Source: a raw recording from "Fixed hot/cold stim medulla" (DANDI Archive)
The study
The authors warm and cool water flowing past live larval zebrafish and ask how neurons of the medulla represent hot and cold stimuli.

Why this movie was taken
It is one of many, with optical planes recorded one after another, each during its own run of the same temperature sequence. This is plane index 10 of fish 72 (5 days post fertilisation, nac -/-; Elavl3-H2B:GCaMP6s), aimed at the medulla; neighbouring regions may be included. GCaMP6s sits in neuronal nuclei: each small spot is a nucleus, brighter when its neuron is active. One grey panel, 171 frames, 0-1068 s, each a 6.3 s average (15 raw frames), so faster events are blurred; 0.893 µm pixels. Fixed contrast, gamma 0.75, light smoothing; no motion or bleaching correction. Speckle is photon noise, the focal plane can drift slightly and the picture may be rotated or mirrored. Approximate temperature: 24.8 °C at start; cools 34-79 s to 19.6; back to 24.8 by 107 s; warms from 141 s, with a slight dip, to about 33 at 217-227 s; drifts to 31.3 by 323 s; cools to 19.5 by 418 s; near 18.9 until 499 s; near 25 at 545-629 s; near 31.6 at 662-731 s; 25.7 by 813 s; near 19 at 926-971 s; 28.1 at 1010-1024 s; 25.8 at 1053 s; 28.8 at end.

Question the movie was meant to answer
Does the brightness of nuclei in this plane change with water temperature, and if so which nuclei, where and when?

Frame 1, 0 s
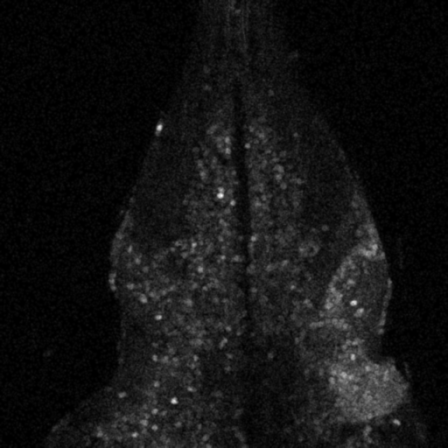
The medulla of this 5-day-old larva is probably seen tapering toward the spinal cord at the narrow end, with more anterior brain at the broad end. Neuronal nuclei crowd into columns on both sides of a dark midline, while the dark lateral zones are probably neuropil, where axons and dendrites meet but few nuclei lie. The two sides differ: one broad-end flank holds a dense, diffusely bright cell mass, possibly cerebellar or tectal, and the other holds scattered nuclei, probably because the plane is tilted.

In larval zebrafish, trigeminal and other somatosensory neurons detect skin temperature and carry it into the hindbrain, where circuits combine heat and cold signals to adjust swimming. Firing admits calcium, which reaches the nucleus and brightens H2B:GCaMP6s, so each nucleus gives a slow, smoothed activity report. The flow will test whether neurons follow absolute temperature, its direction of change, or neither.

At 24.8 °C, before the first cooling, most nuclei are dim, with a few bright ones beside the midline, in the lateral cell groups and toward the broad end. These may be spontaneously active neurons, or simply cells with high expression or resting calcium; one frame cannot separate these, so it serves as the baseline.

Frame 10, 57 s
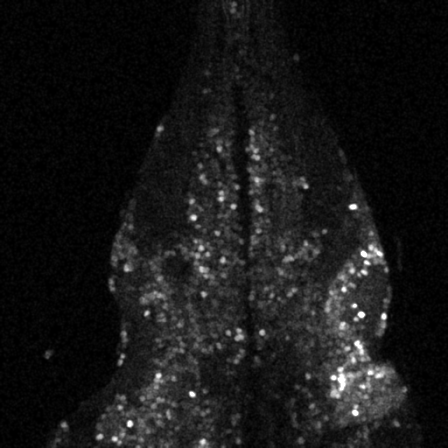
Cooling is recruiting a selective set of neurons across this plane, with the water now roughly halfway down its ramp toward 19.6 °C. From 13 to 25 s, at steady temperature, most nuclei stay dim; some are brighter by 38 s, just after cooling begins, and many more by 50 and 57 s. The strongest group borders the lateral neuropil and continues into the edge of the dense cell mass. Others lie in the columns flanking the midline, with a small cluster on both sides of it toward the broad end. Many neighbours stay dim, so this is not simply cold making all GCaMP brighter.

Cold-sensitive sensory input probably drives some of these cells, while others may reflect swimming or arousal. Slow nuclear calcium cannot yet separate falling temperature from cold itself. The weaker response on the opposite flank may reflect tilt.

The 0 s frame is a poor baseline: different nuclei were in focus by 13 s, so 13–25 s serves better.

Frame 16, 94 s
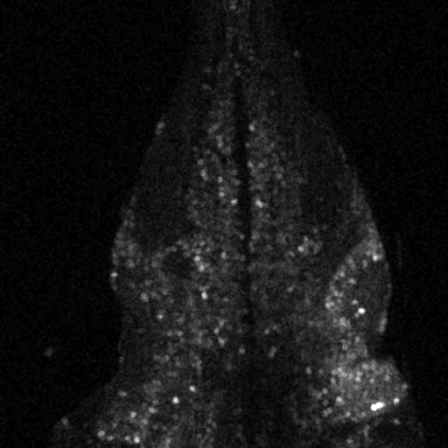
The cold-recruited population keeps building as the water nears its minimum, then switches off rapidly once rewarming starts. Nuclei along the lateral neuropil border, in the dense mass's edge and in the midline columns are brightest around 69–75 s. The brightly lit area has already roughly halved at 82 s, seconds after the turn, and most nuclei are near their dim neighbours by 88–94 s.

The water is near 22 °C at both 57 and 94 s, so absolute temperature alone does not explain the activity. Slow calcium decay would leave nuclei brighter during rewarming, yet they are dimmer. Many probably follow falling temperature, perhaps because cold-driven input adapts or rewarming inhibits them; declining arousal or swimming could contribute.

One nucleus in the lateral neuropil stays bright, suggesting sustained activity or high baseline signal. An adjacent pair at the dense mass's far edge brightens from 82 s, a candidate response to the end of cooling or to warming. The tissue slides about 2.5 µm along the body axis between 75 and 94 s, but under 1 µm of that comes before 82 s, so a focal shift can explain some late fading but not its start.

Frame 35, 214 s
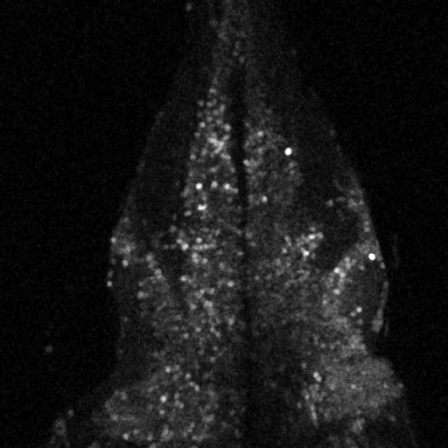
Heat recruits a large population of neurons abruptly, late in the warming, as the water passes roughly 31–32 °C on its way to its 33 °C peak. After cooling ended, most nuclei fell quiet. They stay dim when the water first reaches 30 °C around 163–170 s, through the dip that follows, and still at 207 s, apart from isolated flashes; within one 6 s average, by 214 s, many are bright. Warming alone therefore does not drive this group in proportion; a high-temperature threshold, or accumulated heat input, is more likely. Heat-evoked swimming or arousal could also contribute.

The strongest activity is in the midline columns, two to three times stronger on one side, with a cluster beside the opposite lateral neuropil. The dense cell mass responds little beyond its midline-facing edge. The one-sidedness may reflect turning or tilt. The tissue slides along the body axis as the water warms, but barely between 207 and 214 s, so refocusing is a poor explanation for the sudden onset. It still makes cell-by-cell matching with the cold group unsafe.

The far-edge pair in the dense mass had faded by 113 s and shows only one single-average flash, at 170 s, so a steady warming response there is unsupported; the "sustained" neuropil nucleus also dimmed.

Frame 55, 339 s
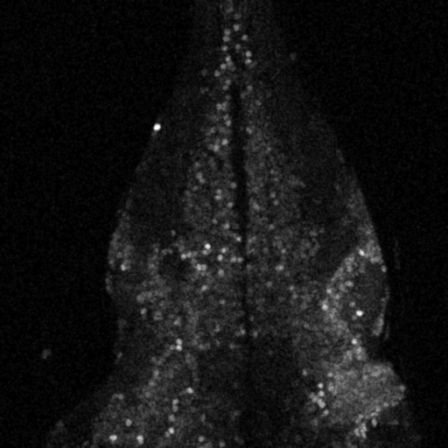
The heat-recruited neurons fall back quickly: most of the drop in the midline columns comes within one or two 6 s averages, and they are mostly dim by 232 s although the water is still close to its peak. Sustained heat coding is therefore unlikely for most of them. A transient response that adapts, or a burst of swimming or arousal near the peak, fits better and weakens the simple high-temperature threshold I favoured. The tissue shifts only slightly during the sharpest fall. The lateral neuropil border brightens from 220 s as the columns fade, perhaps a slower heat response, though the plane then slides further.

From 276 s, while the water stays near 31–32 °C, a smaller set of nuclei brightens in one midline column and in a band crossing that side. Nuclei toward the spinal cord emerge gradually, already before cooling starts, so slow focal drift is likely there.

As cooling begins, a brief burst at 327 s lights nuclei on both sides, beside the two lateral neuropils and in the crossing band, and has mostly passed by 333 s. This may be an arousal or swim-related event triggered by the turn toward cooling. At 339 s there is no broad recruitment like that seen at a similar point and rate in the first ramp. Falling temperature alone may thus be insufficient; the cold-recruited cells may also need cooler water.

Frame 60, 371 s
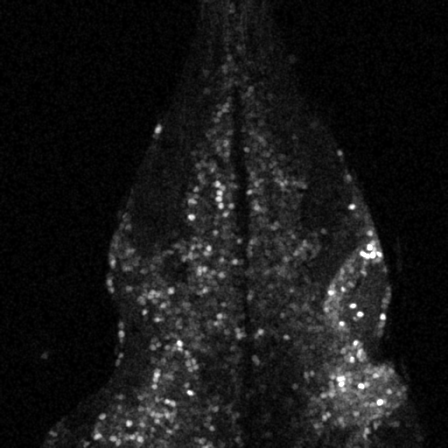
Sustained cooling is now recruiting neurons, after a delay, while the water is still fairly warm, probably near 28 °C at 352 s and 25 °C by 371 s. A tight cluster at the outer rim of the lateral neuropil builds stepwise from 346 s and is the brightest group by 358–371 s. A second nucleus inside that neuropil joins its already bright neighbour from 358 s, and a short row brightens in one midline column. Scattered nuclei in the dense mass and the opposite broad-end flank also brighten.

These temperatures are at or above the quiet 24.8 °C baseline, so my suggestion that these cells need cooler water looks wrong. Falling temperature, or cold relative to recent warmth, fits better; the delay could reflect integration of the drop or slow nuclear calcium.

Nuclei toward the spinal cord fade while fibre-like streaks appear there, indicating focal drift. Drift may explain some new nuclei in the dense mass, but less easily the rim cluster's brightening in place.

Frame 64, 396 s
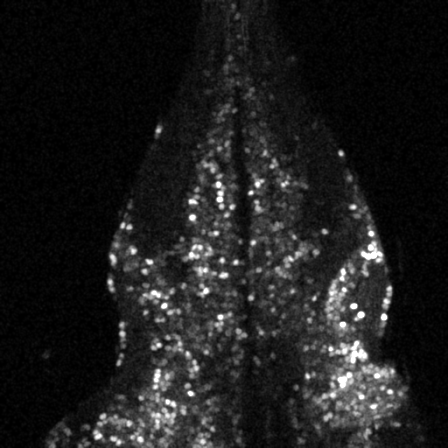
Cold recruitment now spreads from a few early cells to a broad population, as the water falls from roughly 25 to 22 °C. Nuclei along the lateral neuropil border and its outer rim, and in the cluster joining that border to the dense mass, brighten progressively from about 383 s. Both midline columns, the opposite lateral edge and the opposite broad-end flank follow, strongest by 396 s. The early rim cluster and neuropil pair stay bright, so their activity persists during the fall.

Many regions match those of the first cooling, and widespread recruitment again appears near 22–23 °C, although this ramp began far warmer and has run much longer. I dismissed a need for cooler water too quickly: it may hold for this later majority, combined with falling temperature, while the early cells respond to relative cooling. Accumulated cold input or arousal could also explain the spread. Many landmark nuclei hold position, so drift alone is unlikely, though slight refocusing may add some cells.

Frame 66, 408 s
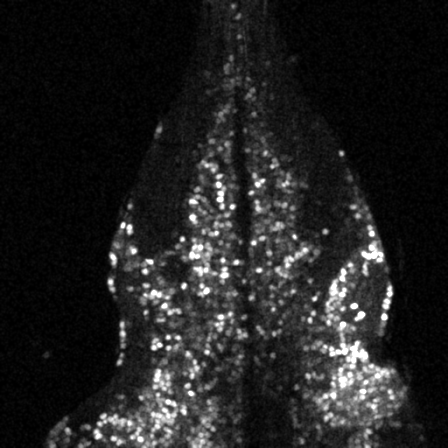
Cold recruitment is still growing as the water falls through roughly 21 °C, reaching its widest extent so far at 408 s. Every cold-recruited territory strengthens through 402 and 408 s. The border of the lateral neuropil, both midline columns, the oblique row and the opposite broad-end flank gain by about 40–50% since 396 s, and the cluster joining border to mass by about a third. The dense cell mass was already well recruited and gains about a quarter, but more of its interior nuclei now light up, beyond the edge group that dominated the first cooling. If the mass is cerebellar, its granule cells could be receiving widespread sensory or swimming-related input, but this plane cannot identify them.

The early rim cluster and neuropil pair remain bright, so they show no obvious adaptation, though display saturation hides further changes. A few nuclei on the outer margins dim and the neuropil stays dark, arguing against a uniform cold effect on GCaMP. Slower calcium clearance in the cold could still add to the build-up. The tissue holds almost still, so refocusing adds little here. The coming cold hold should separate falling temperature from cold itself.

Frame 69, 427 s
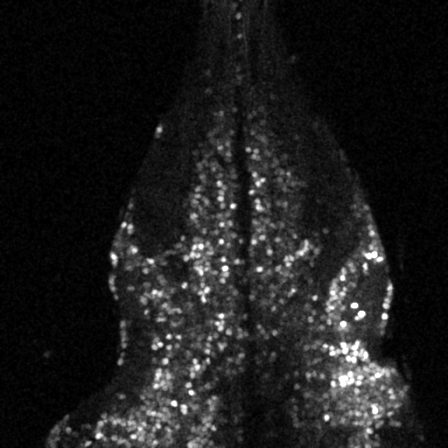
The broad cold-recruited population starts to quieten as the fall in temperature ends, even though the water has reached its coldest, roughly 19 °C. From their peak at 408 s, nuclei in both midline columns, the lateral neuropil border, the rim cluster and the opposite broad-end flank fall to about 60–65% of their signal by 427 s. The dense mass and the cluster joining it to the border lose only 10–15%. Because no rewarming has begun, rewarming inhibition cannot explain this decline. These neurons more likely follow falling temperature or adapt to cold, although waning swimming or arousal could contribute. It also argues against slow calcium clearance in the cold as the main cause of the earlier build-up.

A subset resists: the neuropil pair, parts of the outer rim, the joining cluster and most of the mass stay bright, making them candidates for longer-lasting cold signalling. The nucleus at the lateral end of the oblique row is instead getting brighter as its neighbours dim. Most landmarks in the middle of the plane hold position, so their dimming is probably real. Toward the spinal cord, nuclei disappear as fibre-like streaks emerge, so drift likely exaggerates the loss there.

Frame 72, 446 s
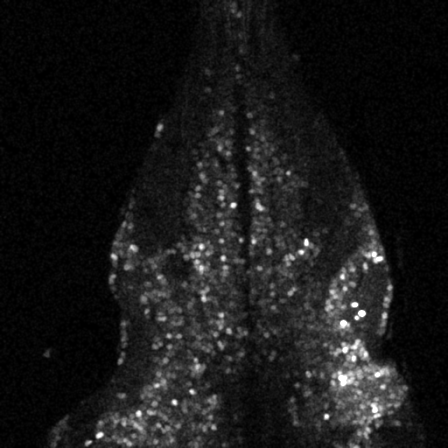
Most cold-recruited neurons keep quietening while the water is held near 19 °C, so cold alone does not sustain their activity. Nuclei in both midline columns, the lateral neuropil border and the opposite broad-end flank dim steadily through 433, 440 and 446 s, to about a third of their peak, mostly in place, which argues against drift as the main cause. Their input probably tracks falling temperature or adapts, though fading arousal remains possible.

This decline is slower than after the first cooling, when most cells dimmed within about 12 s of rewarming. Rewarming may therefore actively hasten the shutdown, or calcium may clear more slowly during this longer cold period.

The sustained candidates now narrow. The neuropil pair, a nucleus at that neuropil's edge, a few rim cells and a compact group in the dense mass stay bright, while much of the outer rim and the cluster joining border to mass weaken. The nucleus at the lateral end of the oblique row goes the other way: it brightens from about 421 s, after the ramp has ended, and holds a plateau from 433 s as its neighbours fade. Its timing fits cold itself better than falling temperature, and since the tissue barely moves, refocusing is less likely.

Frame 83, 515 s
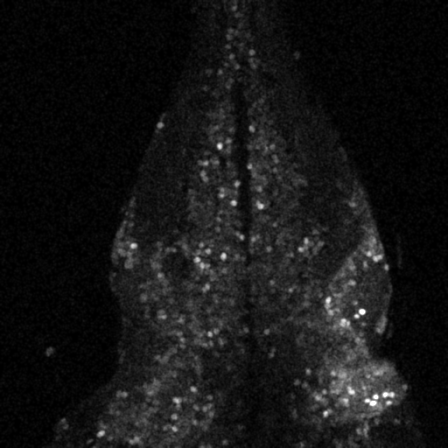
Rewarming now shuts down much of the remaining cold-evoked activity. While the water stayed near 19 °C, the cluster joining border to mass kept weakening, but the midline columns brightened slightly again around 459–465 s and then held a plateau to about 490 s. Nuclei toward the spinal cord came into view abruptly at 459 s, so a small focal shift probably contributes to that rebound. The brighter neuropil nucleus, the neuropil's edge nucleus and the nucleus ending the oblique row stayed bright through 503 s. By 515 s, about 16 s into rewarming, most cells dim sharply, across the columns, border and opposite broad-end flank. The water is still cool, so rising temperature probably removes cold drive or engages inhibition, as after the first cooling.

The oblique-row nucleus's long plateau, halving between 503 and 515 s, suggests sustained cold signalling. One neuropil nucleus nearly disappears while its partner stays bright, so the pair no longer acts together.

A row in the dense mass, with a separate nucleus nearer its middle, lights up mainly at 509–515 s; these are candidate warming responses. A bright pair beside the row weakens over the same seconds and the tissue is starting to slide, so a focal shift could explain the row.

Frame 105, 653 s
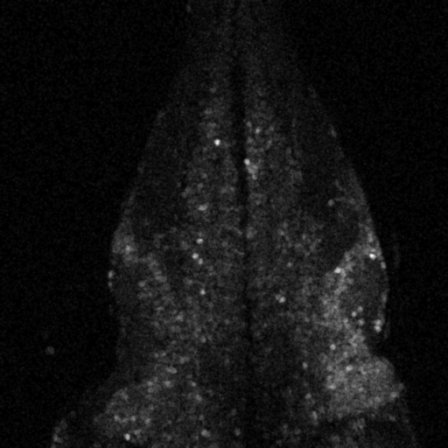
Rewarming completes the shutdown of cold-evoked activity and triggers its own brief events. At 528 s, with the water near 22–23 °C, nuclei beside both lateral neuropils and in the dense mass flash together for one or two averages, resembling the 327 s burst. The image smears along the body axis in the same average, so the larva probably moved and these cells may be swim-related. By 540 s both midline columns and the neuropil border are largely quiet.

The dense-mass row has gone, but the nucleus nearer the middle of the mass, which lit at 515 s, stays bright to about 546 s and is joined by a neighbour; both fade by 559 s. They probably respond to rewarming, although the tissue slides over the same period.

At a steady 25 °C, the border strip brightens modestly around 559 s, then fades. The main lateral-neuropil nucleus and a small companion, dim from 540 s, brighten by 609–628 s and dim again by 653 s, while the second nucleus of the former pair stays dark. Nearby landmarks vanish with them, so recurrent focal shifts could explain much of this.

By 653 s, 24 s into warming, only scattered cells are bright, with no broad heat recruitment, as midway through the first warming. One midline-column nucleus stays bright from 584 s across steady and rising temperature, so it probably does not track temperature.

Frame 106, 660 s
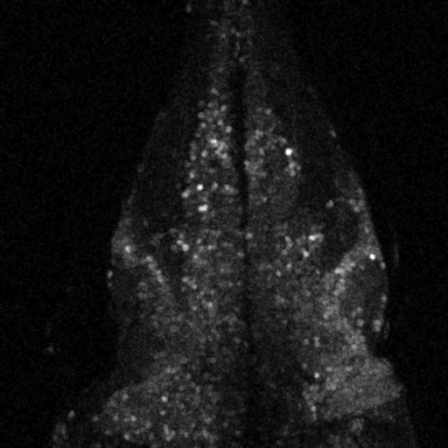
Heat recruits a large population again, abruptly, as warming nears its end at about 31 °C. Within one 6 s average, nuclei light up densely in the midline column toward the spinal cord, about twice as strongly on one side. Smaller groups appear in the opposite column's outer edge and beside its lateral neuropil. The pattern matches 214 s closely, largely nucleus for nucleus, so a specific set of neurons is recruited repeatably. It overlaps little with the cold-evoked pattern, which suggests a different population, although cold and warm periods are seen at slightly different depths. The dense mass does not join.

The first warming ramp reached about 30 °C at 164 s without a burst, and water held at 31–32 °C evoked none, so hot water that is still warming, rather than high temperature alone, probably triggers it. Sudden onset late in both ramps suggests heat input reaching a threshold near 30–32 °C, perhaps engaging premotor neurons for escape swimming; swimming itself is not visible.

The tissue has been sliding along the body axis since warming began, but it moves only about 0.5 µm between 653 and 660 s. Refocusing may swap a few nuclei, yet it cannot easily produce so sudden and repeatable a burst.

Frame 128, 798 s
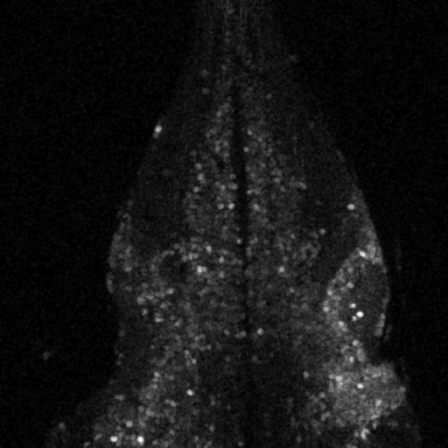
The heat-recruited neurons switch off although the water stays near 31–32 °C, and slow cooling then draws in only a limited set. Both midline columns have largely dimmed by 685 s and remain quiet at 704 and 729 s, repeating the collapse after the first heat peak. A transient response to the end of warming, or a brief bout of swimming or arousal, again fits better than sustained heat coding. The lateral neuropil border brightens for some 20–30 s as the columns fade, as it did after 214 s; a slower heat response or the sliding plane could cause this.

From 754 s, about 23 s into cooling, nuclei brighten in one midline column beside the lateral neuropil, with scattered cells in the dense mass and opposite broad-end flank. In the lateral neuropil the second nucleus, dark until about 772 s, is clearly lit by 785–798 s, a good candidate for a cooling response. Its brighter neighbour started rising by 710 s, before cooling and alongside an outer-margin nucleus, so refocusing probably restored those two. The neuropil border shows no broad cold surge: this ramp is slower and the water is still near 27 °C, so rate or depth of cooling may limit recruitment.

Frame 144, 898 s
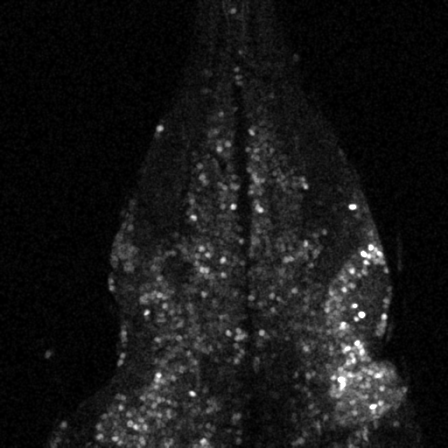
The cold-recruited population first quiets as slow cooling ends near 25.7 °C, then returns broadly on the way to 19 °C. By 848 s the midline columns, opposite broad-end flank and cluster joining border to mass are dim. A few cells lead the return by 880 s, including an outer-rim nucleus and part of that cluster. By 898 s the neuropil border, rim, cluster, dense-mass interior, both columns and opposite flank are bright. Much of this matches the earlier cold ramps, so the recruitment is repeatable. Its abruptness probably reflects faster or deeper cooling driving more cells past threshold, though arousal could contribute.

The two main lateral-neuropil nuclei now separate. The brighter one dips around 829 s and recovers by 842 s at nearly steady temperature, so it does not simply track cooling. The second fades when cooling slows, stays low at 848–860 s and brightens again from 873 s as cooling resumes, as expected of a cooling-driven cell.

A pair at the dense mass's far edge lights up at 810 s as cooling slows, gains neighbours by 829 s and is mostly gone by 867 s. It lies where a pair lit at 82 s, at the end of the first cooling, so some cells there may signal that cooling has stopped. The tissue is nearly still through this flare, so refocusing is a weaker explanation.

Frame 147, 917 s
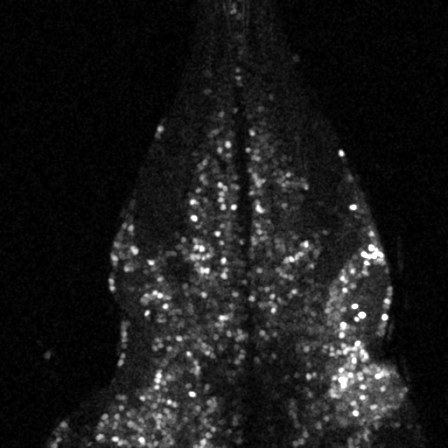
Cold recruitment deepens in a consistent order as the water nears its roughly 19 °C minimum. The outer-rim cluster, the main lateral-neuropil nuclei and much of the cluster joining border to mass were already bright at 898 s and stay so. Later growth comes mainly from the midline columns: nuclei there and along the oblique row strengthen stepwise through 905, 911 and 917 s, as do cells at the opposite lateral edge and broad-end flank. More of the dense mass's interior also lights up, reaching its maximum around 911 s.

The long cooling ramp likewise recruited rim and neuropil cells before the broader population. The early cells may receive stronger or more direct cold input, with the others needing deeper or accumulated cooling, though display saturation could hide further growth in the early group and exaggerate its lead.

An outer-margin nucleus brightens from 911 s and is strong by 917 s. It also lit late in the first two strong coolings, at 69–75 s and from about 377 s, and was dark otherwise, so it is probably a genuine cold-recruited cell, although the tissue returns to a similar position each time. A small cluster beside the midline toward the broad end dims slightly, arguing against a uniform cold effect. Most landmarks hold position.

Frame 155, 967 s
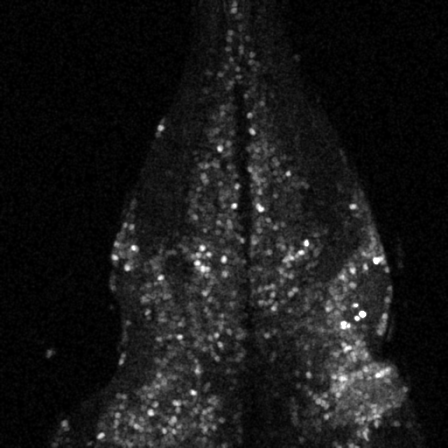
Most cold-recruited neurons quieten again once the water settles near 19 °C, repeating the first cold hold and supporting a response to falling temperature, or one that adapts, over steady cold coding. The rim cluster fades first, already down by about a quarter at 929 s and to roughly half by 942 s. The cluster joining border to mass and one midline column toward the spinal cord follow, near half by 955 s. The other column, the broad-end parts of both columns and the opposite lateral edge fade less, keeping most of their signal through 955 s. Waning arousal could contribute, but rewarming has not begun. Thus the early-recruited rim cells are also among the first to adapt here.

A small set resists: the lateral-neuropil nuclei, the pair at that neuropil's edge and the lateral-end nucleus of the oblique row, which holds a plateau. That repetition makes chance refocusing a weaker explanation for the row nucleus and strengthens it as a sustained cold candidate. The brighter neuropil nucleus is less certain, having also been bright at 848 s, before the last cooling surge.

Nuclei toward the spinal cord emerge late while the dense mass's interior turns diffuse, so drift probably affects those losses. Many landmarks near the midline hold position.

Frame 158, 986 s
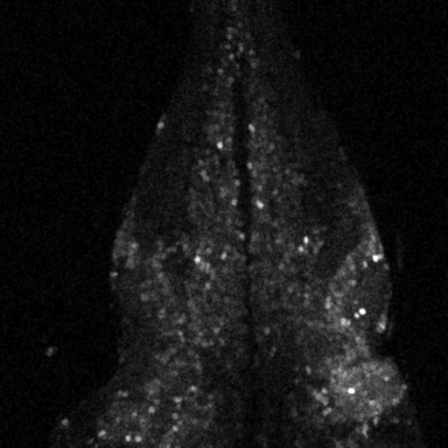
Rewarming again shuts down much of the remaining cold-evoked activity, about 15 s after the cold hold ends. Border and midline-column nuclei begin weakening by 974 s and fall faster through 980 and 986 s, as do the cluster joining border to mass and the opposite broad-end flank. This steeper decline than during the hold repeats 515 s, so rising temperature probably withdraws cold drive or engages inhibition, rather than adaptation alone.

The sustained candidates separate. The pair at the neuropil's edge and the oblique-row nucleus dim but remain visible, while the brightest lateral-neuropil nucleus and one rim spot stay strong. Slow calcium decay, partial cold drive or high baseline signal could explain the holdouts.

One nucleus inside the dense mass switches on at 986 s, having been dark throughout this cooling and cold hold. It lies where a nucleus switched on at 515 s, and both times the water was near 21 °C and about 15 s into rewarming. That repetition makes it a good candidate for a warming-responsive cell. A pair in the opposite broad-end flank also brightens but lacks that support. The tissue slides in both rewarmings, so refocusing could still contribute and exaggerate the losses.

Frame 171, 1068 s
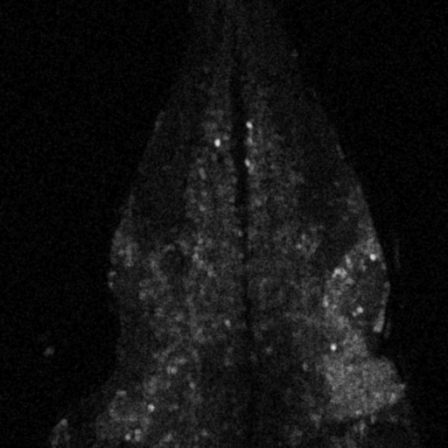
Rewarming finishes quieting the cold-evoked activity, and the mild final swings do not evoke the broad heat burst seen twice above 30 °C. A different brief burst appears at 992 s, when the water passes about 22–23 °C. Nuclei beside both lateral neuropils and in the dense mass flash, closely matching 528 s, and the image again smears along the body axis. A repeatable rewarming-evoked movement, with its motor or sensory activity, is the likeliest cause. By 999 s the oblique-row nucleus is dim and the lateral-neuropil cells are nearly gone, while a rim nucleus stays bright. The water reaches only about 28–29 °C, so the missing heat burst fits a requirement for hotter water.

The dense-mass nucleus that switched on at 986 s stays bright to about 1024 s, joined by a neighbour near 1005–1011 s, and fades during the slight cooling. That repeats 515–546 s and supports a small warming response, although the tissue slides both times.

The neuropil border looks brighter from 1011 s, peaks around 1043 s during slight cooling, and dims by 1068 s. It was already bright before cooling began, and tissue outlines change by 1011 s and return by 1055 s, so a reversible focal shift probably explains much of this. Across the recording, repeatable cold recruitment during falling temperature is the firmest result.

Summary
Neurons in this medullary plane respond mainly to cooling as it happens, with a smaller, briefer response to heat. Skin thermosensory input probably drives both, and nuclear GCaMP6s reports them slowly. Cooling recruited nuclei along the lateral neuropil border and rim, in the dense mass and in the midline columns at 38–75 s, and rewarming quieted them by 94 s. The long ramp from 31 °C first activated rim and neuropil cells (346–371 s), then both columns, the neuropil border, the opposite broad-end flank and more of the dense mass, peaking at 408 s. Most then faded while the water stayed near 19 °C (415–503 s), leaving a small persistent set, and rewarming hastened the decline (515–540 s). The third strong cooling repeated this sequence (880–986 s), whereas slower, milder cooling at 754–798 s recruited few cells. Heat evoked abrupt bursts late in warming (214 and 660 s), in largely the same cells and stronger on one side, that ended although the water stayed hot. Other brief, bilateral bursts came as cooling began (327 s) and midway through two rewarmings (528 and 992 s), the last two with signs of body movement. By 1068 s most nuclei were dim again.

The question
Partly answered. Many nuclei change brightness with water temperature, and the clearest change is brightening during falling temperature, in the neuropil border and rim, the cluster joining border to mass, the dense mass, both columns and the opposite broad-end flank. The 57–75, 371–408 and 898–917 s frames show it, and the tissue moves little during these ramps. Dimming during the cold holds (427–446, 936–967 s) argues against simple coding of absolute cold for most cells. Heat responses at 214 and 660 s are repeatable and too sudden to be refocusing. No large, steady warming-responsive group appeared, but one dense-mass nucleus and a neighbour lit in both later rewarmings (515–546 and 986–1024 s). The tissue slid by up to about 5 µm along the body axis as the water warmed, so focus partly follows the stimulus. This, unseen swimming or arousal, and slow nuclear calcium prevent secure cell-by-cell tuning or separation of sensory from motor activity.

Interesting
1. Rim and lateral-neuropil cells led the broader population in the long ramp (346–371 s versus 383–408 s), with similar ordering near 880–917 s. They may receive more direct cold input. The rim cluster was also among the first to fade in the second cold hold. Confidence is moderate, because display saturation exaggerates the lead and one neuropil nucleus brightened before the last surge. Motion-corrected volumetric imaging with several cooling rates, plus trigeminal ablation, could test this.

2. The oblique-row nucleus and neuropil-edge cells stayed bright through both cold holds, then dimmed on rewarming. In the long ramp the row nucleus rose only after the water had reached its coldest (421–433 s), while its neighbours faded, so it may signal cold itself. Confidence is moderate for the row nucleus and lower for the others. Holds of varied length and depth, with a structural reference channel, would separate persistence from refocusing.

3. Both heat bursts used largely the same nuclei, two to three times stronger in one midline column, and collapsed in sustained heat. They could reflect premotor activity for a turn or escape. The bursts at 528 and 992 s involve a different, bilateral set and coincide with image smear near 22–23 °C, so rewarming may trigger movement. Confidence is moderate that the two types are distinct and low for their function. Tail recording, several fish and paralysed controls with fictive-swim recording would test it.

